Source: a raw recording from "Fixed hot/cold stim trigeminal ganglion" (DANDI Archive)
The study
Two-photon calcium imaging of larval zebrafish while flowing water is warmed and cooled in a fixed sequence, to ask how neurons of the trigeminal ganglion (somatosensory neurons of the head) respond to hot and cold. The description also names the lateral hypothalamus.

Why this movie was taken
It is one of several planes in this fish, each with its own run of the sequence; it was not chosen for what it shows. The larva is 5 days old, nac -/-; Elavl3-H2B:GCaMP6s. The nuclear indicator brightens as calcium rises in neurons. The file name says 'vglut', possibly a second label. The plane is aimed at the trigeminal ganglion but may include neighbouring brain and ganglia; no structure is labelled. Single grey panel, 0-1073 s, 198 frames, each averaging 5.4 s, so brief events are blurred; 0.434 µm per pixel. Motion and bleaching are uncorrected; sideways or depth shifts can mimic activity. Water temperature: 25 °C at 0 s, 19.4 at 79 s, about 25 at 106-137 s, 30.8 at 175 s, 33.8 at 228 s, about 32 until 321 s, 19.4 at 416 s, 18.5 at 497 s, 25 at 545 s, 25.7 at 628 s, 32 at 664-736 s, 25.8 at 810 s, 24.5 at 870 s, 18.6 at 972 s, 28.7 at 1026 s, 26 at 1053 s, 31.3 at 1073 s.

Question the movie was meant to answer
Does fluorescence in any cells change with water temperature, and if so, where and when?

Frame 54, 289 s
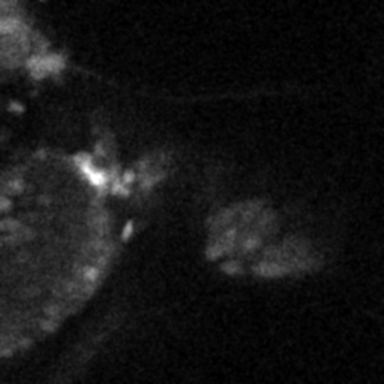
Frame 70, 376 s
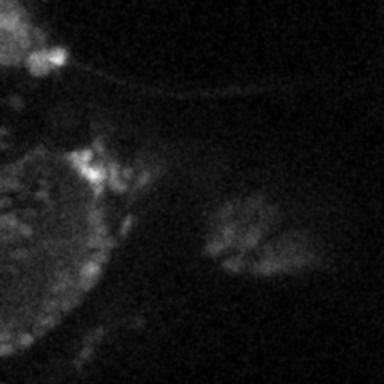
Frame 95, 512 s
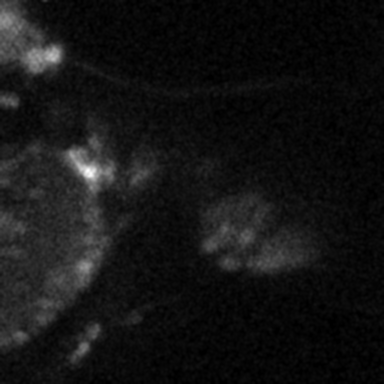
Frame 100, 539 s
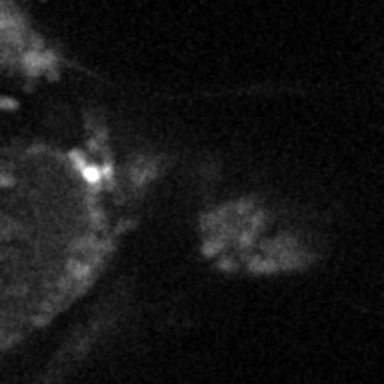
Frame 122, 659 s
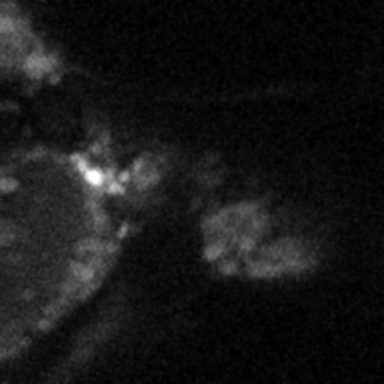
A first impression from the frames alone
One cell or tight knot brightens with every cooling, combining a cooling response with a sustained cold response. Seen: the process end outshines its neighbour in all four coolings (about 54-87, 364-512, 795-855 and 888-964 s) and matches it in warm water (153, 212, 289, 332 and 1062 s). In the third cooling it brightens while the water is still at or above about 25 °C. In the second it stays bright through about 90 s of cold. The neighbouring half of the cluster changes much less, and at 1062 s the smooth cluster and visible process return without the bright end. Inference: firing driven by falling temperature plus weaker firing in steady cold. The rise above baseline temperature is notable because it argues against a simple cold threshold. Depth shift could still contribute, because the head moves with the water.

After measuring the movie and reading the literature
A head cell brightens as water cools
In a young zebrafish, one cell or tiny knot of cells near the trigeminal ganglion brightened in all four large coolings, twice while the water was still above 25 °C, and stayed bright during steady cold; whether it compares the water with what came before is not settled.

Near the front of the trigeminal region, at the edge of another tissue mass, lies a two-lobed cluster. The lobe next to a thin process brightened in 4 of 4 large coolings. Its median intensity was 0.13-0.29 in warm water and at the start, and 0.63, 0.83, 0.54 and 0.87 in the coolings, while the adjoining lobe stayed between 0.31 and 0.47. Two corrections to the first reader: the spot is usually dimmer than its neighbour in warm water, and two small dips in temperature produced little. The neighbour also brightens slightly in cold, so a small shared component is present.

What could not be tested comes first. There is no calcium-insensitive reference, no z-stack, and only one order of stimuli. The head moves in depth with temperature, and depth alone can describe much of the trace. I therefore compared frames matched on tissue outside the cluster. The colder frame was brighter in 94% of 205 pairs here, 97% of 260 in plane 5, 96% of 276 in fish 98 and 83% of 134 in fish 97; no time-shifted temperature trace did as well. The pairs are not independent, since each recording has four large coolings. Averaging and smoothing cannot produce this timing, but they may hide two nuclei in one spot. A real calcium response to cooling and cold is the best explanation.

In 2 of 4 coolings, both from 32 °C, the spot rose while water was above 25 °C; in the two from about 25 °C it waited for colder water. Fish 98 does likewise: onset at 27.6 and 25.9 °C against 19.8 and 21.9 °C. A single cold threshold does not fit these two recordings. But plane 5 is weak in the third cooling, fish 97 does not show the pattern, and the drop needed from the starting temperature is not constant, from 0.1 to 7.1 °C. Depth-matched support is thin and partly null. Dependence on recent temperature is thus a suggestion in two fish, not a finding.

The spot also stays bright through about 90 s of near-steady cold and dims within about 20 s of warming, which a pure rate detector would not do. Rate adds inconsistently once depth and temperature are included.

Cause and identity are untested: it may be a primary sensory neuron or a central one, and matches across fish rest on position. The record reports no result. The nearest paper I opened models mouse cold endings with dynamic, static and adapting responses (PMC4591370). What remains new is a fish instance. Equal ramps from shuffled holding temperatures with an inert nuclear label would decide it.

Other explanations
1. Depth shift bringing a constantly bright nucleus into the plane (12% as sole cause). For: the ganglion dims with cooling; a six-term depth model alone gives held-out R2 0.72 for P/N, although depth is itself temperature-driven; plane 5's reference lobe fades as its spot brightens, so the raw plane 5 trace is no clean exclusion. Against: depth-matched pairs in plane 4, plane 5, fish 98 and fish 97. The matching is by image features outside the cluster and cannot rule out local tilt.
2. Plain cold threshold with slow indicator (12%). Against: plane 4 and fish 98 brighten at 25-28 °C after hot water but not at 22-23 °C after 25 °C water. For: fish 97 fits it better, temperature alone held-out R2 0.60-0.64, rate adding nothing without depth.
3. Pure rate-of-cooling detector (8%). Against: bright after about 90 s of near-steady cold; at tau 20 s temperature with rate gives held-out R2 0.62, rate alone 0.26.
4. Temperature dependence of GCaMP or optics (4%). For: N brightens slightly too. Against: P changes far more.
5. Motor, arousal or central neuron rather than a primary thermosensory one: not testable here.

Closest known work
Nearest opened: PMC4591370, a model of mouse corneal cold endings compared with recordings. Same: firing rises as temperature falls, stops on warming, weaker static response, TRPM8 desensitisation giving history dependence. Differs: mouse nerve endings, not a fish nucleus in vivo. Left as new: a spot with a dynamic and sustained cold response near the larval zebrafish trigeminal ganglion; its channel and identity are unknown.
PMC6618937 (Fujita et al. 2013; could not be opened; title only, from the reference list of PMC4591370): ambient temperature shifts the TRPM8 threshold.
PMC5025543 (opened): cold and heat as stressors for zebrafish larvae; behaviour and cortisol, no neurons in the passages read.
PMC13121368 (opened at passages found): larval zebrafish activity mapping, trigeminal response to acoustic stimuli; nothing on cold found.
PMC4851551 (abstract only): fly larval cool cells. PMC3765683 (abstract only): mouse coolness-sensing ganglion neurons.

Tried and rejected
Fixed drop of about 3 °C from the starting temperature: fails across recordings. Depth-matched hot-start frames over 1 °C warmer: null in plane 4 (43% of 67), weak in fish 98 at the middle match (54% of 91; 74% of 31 at the tightest). Same-temperature, depth-matched falling versus rising: only +0.11, 79% of 82. Rate added to depth plus temperature: P/N held-out R2 0.819 to 0.816 (tau 8 s), 0.769 to 0.829 (tau 20 s); fish 98 0.668 to 0.646 and 0.635 to 0.682; fish 97 0.623 to 0.739 and 0.694 to 0.753. Plane 4 to plane 5 image matching: best matches collapsed on a few plane 5 frames (188-192), unusable. Plane 1 tip cell: saturated, neighbour changes with depth. Cluster registration jumped by up to 2.4 px in some warm frames, so warm P is less certain. Processing: this is one optical plane, not a projection; 5.4 s averaging and 1.2 px smoothing blur brief events and may merge two nuclei, and cannot create a response locked to four coolings; gamma was undone; the single plane leaves depth as the main risk.

